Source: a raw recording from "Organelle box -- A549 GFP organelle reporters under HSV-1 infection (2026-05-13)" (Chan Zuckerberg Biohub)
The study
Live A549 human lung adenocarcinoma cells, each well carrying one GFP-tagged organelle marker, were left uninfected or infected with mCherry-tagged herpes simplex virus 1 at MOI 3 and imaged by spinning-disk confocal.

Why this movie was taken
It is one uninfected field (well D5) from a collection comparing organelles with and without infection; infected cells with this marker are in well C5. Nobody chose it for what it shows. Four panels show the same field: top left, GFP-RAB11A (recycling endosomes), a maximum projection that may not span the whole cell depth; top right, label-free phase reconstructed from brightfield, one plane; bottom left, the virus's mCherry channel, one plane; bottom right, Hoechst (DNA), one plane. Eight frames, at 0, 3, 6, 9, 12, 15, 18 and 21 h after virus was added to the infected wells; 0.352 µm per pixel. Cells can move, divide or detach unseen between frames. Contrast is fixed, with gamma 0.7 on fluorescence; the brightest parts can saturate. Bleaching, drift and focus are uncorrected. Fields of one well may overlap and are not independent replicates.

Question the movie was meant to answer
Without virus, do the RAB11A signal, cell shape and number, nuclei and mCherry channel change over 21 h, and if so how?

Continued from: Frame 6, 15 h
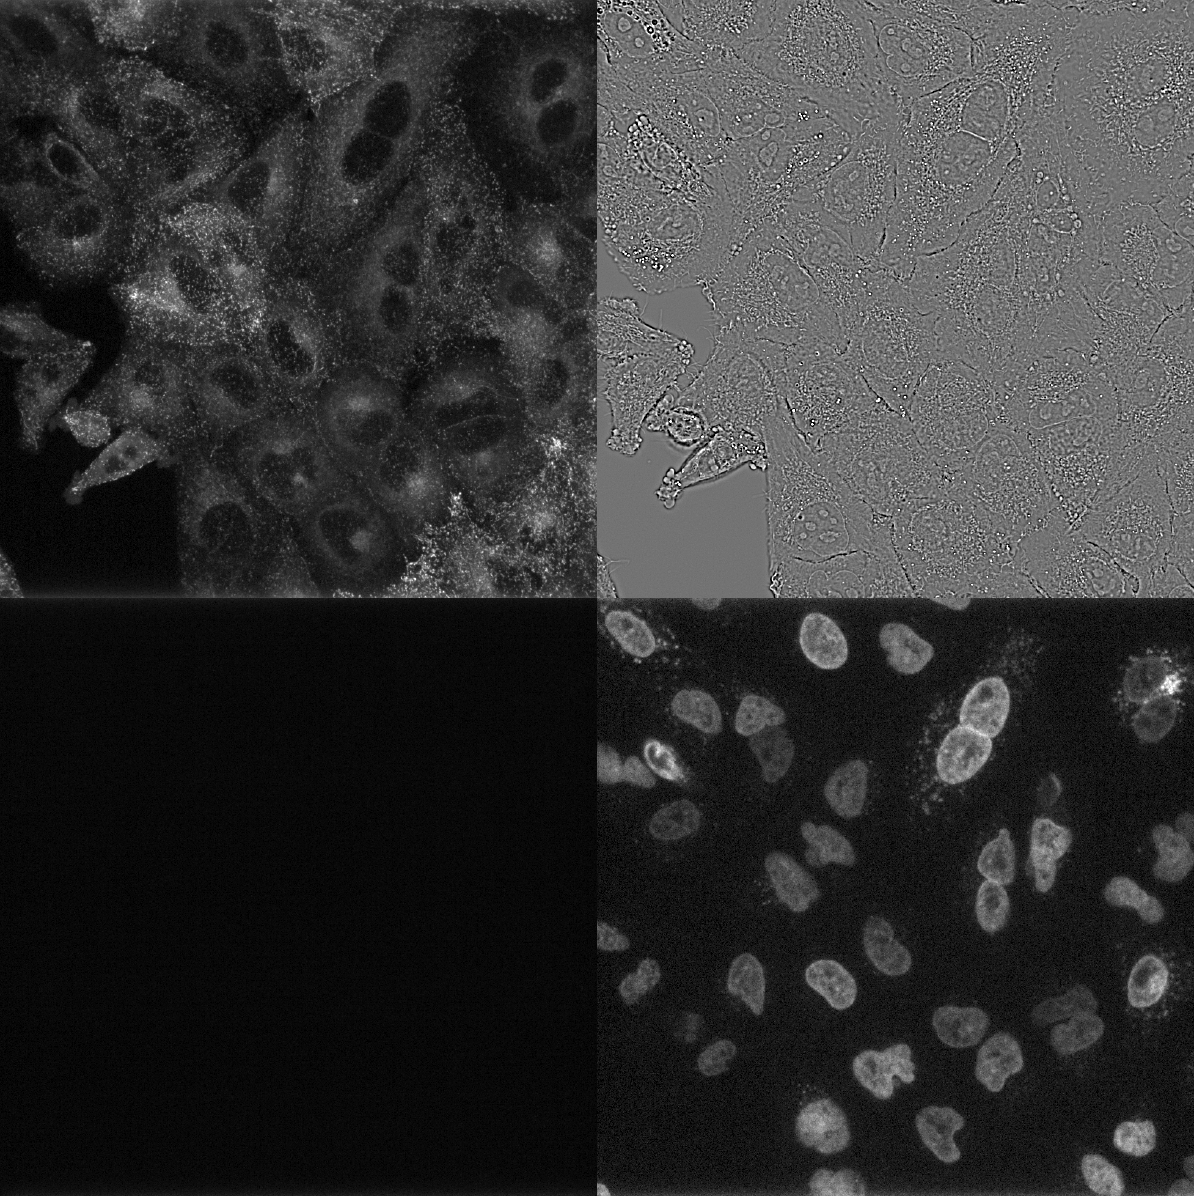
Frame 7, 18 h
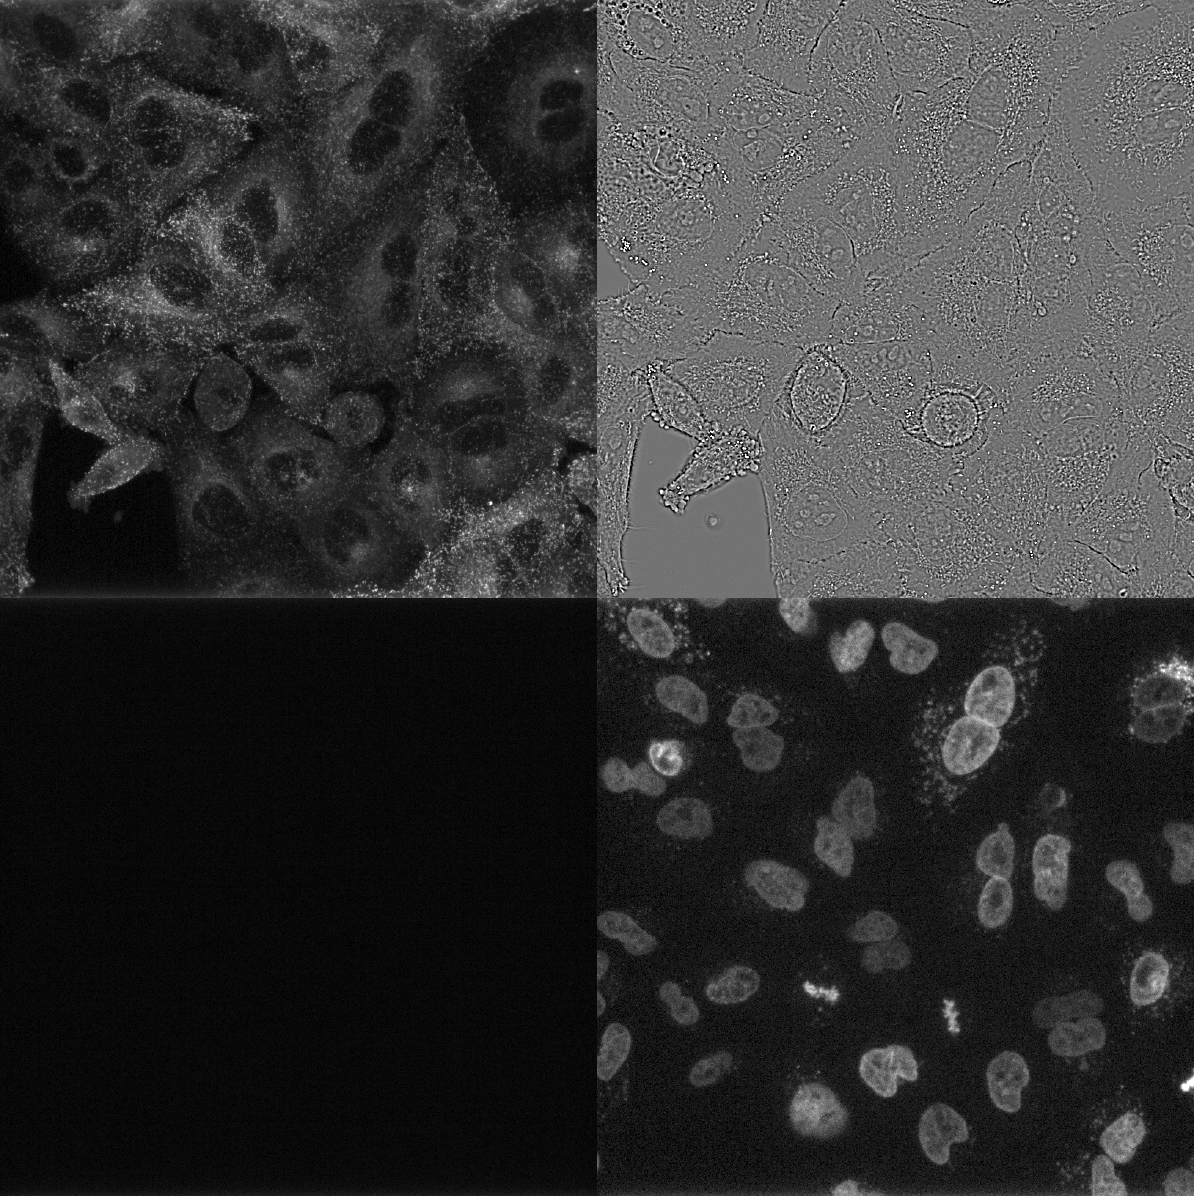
Mitosis is now most evident: two cells in the lower middle of the island have rounded up, each with its chromosomes in a dense, narrow plate, consistent with metaphase seen edge-on. They probably come from the oval nuclei there at 15 h. RAB11A is spread through both bodies with only a small dim patch over the chromosomes, as expected after envelope breakdown, and shows no resolved spindle-pole focus. A third cell at the right edge has rounded over compact DNA and is probably mitotic too. So rounding and RAB11A dispersal occur here without virus. Two more divisions probably passed unseen, since pairs of smaller nuclei replace one nucleus mid-island, just above the metaphase cells, and another at the top of the field.

Elsewhere, cells are closing the remaining gap on the left. The RAB11A-rich mid-left cell has stretched toward it, its puncta filling the extension, while an elongated cell borders it from the left edge. Both daughters of the marginal cell are now spindle-shaped, the rounder one having elongated since 15 h.

Cytoplasmic Hoechst puncta, building up since about 6 h, are strong around several nuclei, notably the large binucleate pair, perhaps as dye collects in acidic vesicles. The crumpled nucleus persists; mCherry remains blank.

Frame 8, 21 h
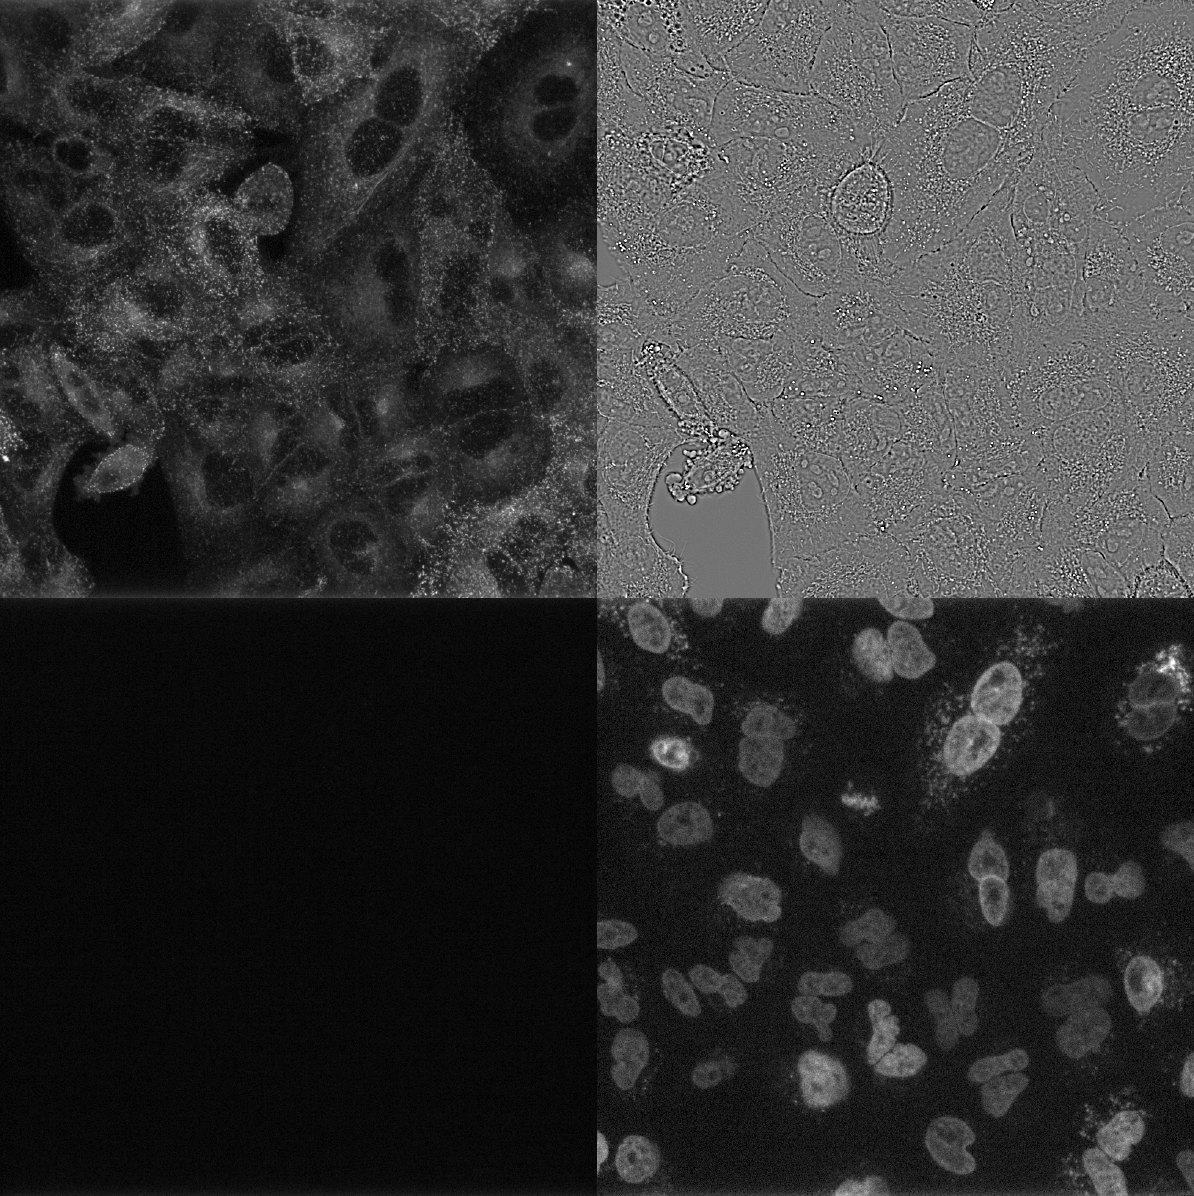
Both 18 h metaphase cells have finished chromosome segregation and flattened into the sheet. Each plate is replaced by two lobed daughter nuclei, separated across the old plate, and RAB11A is punctate around them again. The right-edge cell also has an interphase nucleus, consistent with mitotic exit. Another cell mid-island is now rounded in metaphase with RAB11A dispersed, while the nucleus that touched its own stays in interphase, so those probably belonged to separate cells. In at least three other places across the lower half, two smaller nuclei replace one; thin RAB11A lines part two of these pairs, suggesting further unseen divisions.

The left-hand cell has spread around the remaining gap, leaving about 2% of the field bare. The knobbly daughter beside it now carries larger blebs, but its DNA is neither condensed nor fragmented. Its mother had a similar edge and still divided, so this may be slow reattachment; early death cannot be excluded.

Across 21 h without virus, the cells multiply, close gaps and reshape nuclei, while RAB11A reorganises with cell shape and mitosis but shows no shared change in position. Its signal does fade, by about a quarter on average, perhaps through bleaching or dilution by growth and division. mCherry stays blank throughout.

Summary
GFP-RAB11A marks recycling endosomes, which return membrane and receptors to the cell surface. In these uninfected A549 cells the compartment stays punctate, and its arrangement follows each cell's shape and division.

At 0 h cohesive islands border bare substrate, and some cells cluster RAB11A beside the nucleus. By 3 h migration has nearly closed the inner gaps, without visible mitosis. One cell is in anaphase at 6 h, another in prometaphase at 9 h. A right-hand cell divides unseen by 12 h, and both daughters carry a RAB11A cluster. A marginal cell rounded at 12 h is replaced by two small cells at 15 h, so it probably divided. Two metaphases at 18 h have become daughter nuclei by 21 h, when another cell is in metaphase; several more pairs of daughters appear between frames. RAB11A spreads through rounded mitotic cells and becomes punctate around interphase nuclei again afterwards. By 21 h the sheet is nearly continuous. One daughter of the marginal cell blebs, but its DNA looks intact, so death is not shown.

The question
This field answers it partly. Cell number clearly rises: countable nuclei go from just over 30 to just over 50, through division plus some entry from outside, and free area falls from about 19 to 2% (0 versus 21 h). Shape changes through spreading and mitotic rounding (6, 12, 18, 21 h). Nuclei divide, lobe and smooth, while some binucleate pairs persist. RAB11A reorganises cell by cell with no shared redistribution. Its signal within cells fades by about a quarter on average and more in the brightest parts; two other fields of this well fade similarly, so bleaching, dilution by growth and division, flattening or focus could explain it. The mCherry channel stays blank in every frame, whereas an infected field at the same display scale shows cell signal from 6 h. Three-hour gaps and one well leave rates and typical behaviour open.

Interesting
1. The 6 h anaphase cell's nuclei remain closely apposed to 21 h. A thin RAB11A line lies between them from 9 h and is clear from 12 h, with a RAB11A cluster on each outer side. This is probably a border between two daughters rather than failed cytokinesis, but a lasting bridge is not excluded. Rab11 depletion disrupts abscission in HeLa cells (PMC12395799). Confidence is moderate. Image a membrane marker and CEP55 every few minutes, comparing untagged cells.

2. Two large binucleate pairs do not divide visibly. Hoechst puncta increase around the central pair from about 6 h, and surround the upper-right pair from 0 h, but some cells with one nucleus have them too. Dye may collect in lysosomes; a link to polyploidy or arrest is a guess. Test LysoTracker overlap, DNA content, EdU and p21, varying Hoechst dose.

3. An upper-left cell keeps a compact, strongly stained nucleus from 3 to 21 h, edged by RAB11A in most frames from 3 h and amid large vesicles. It may be stressed, or engulfed by a neighbour. Confidence is low. Test with z-stacks, membrane and LAMP1 labels, and a caspase reporter.

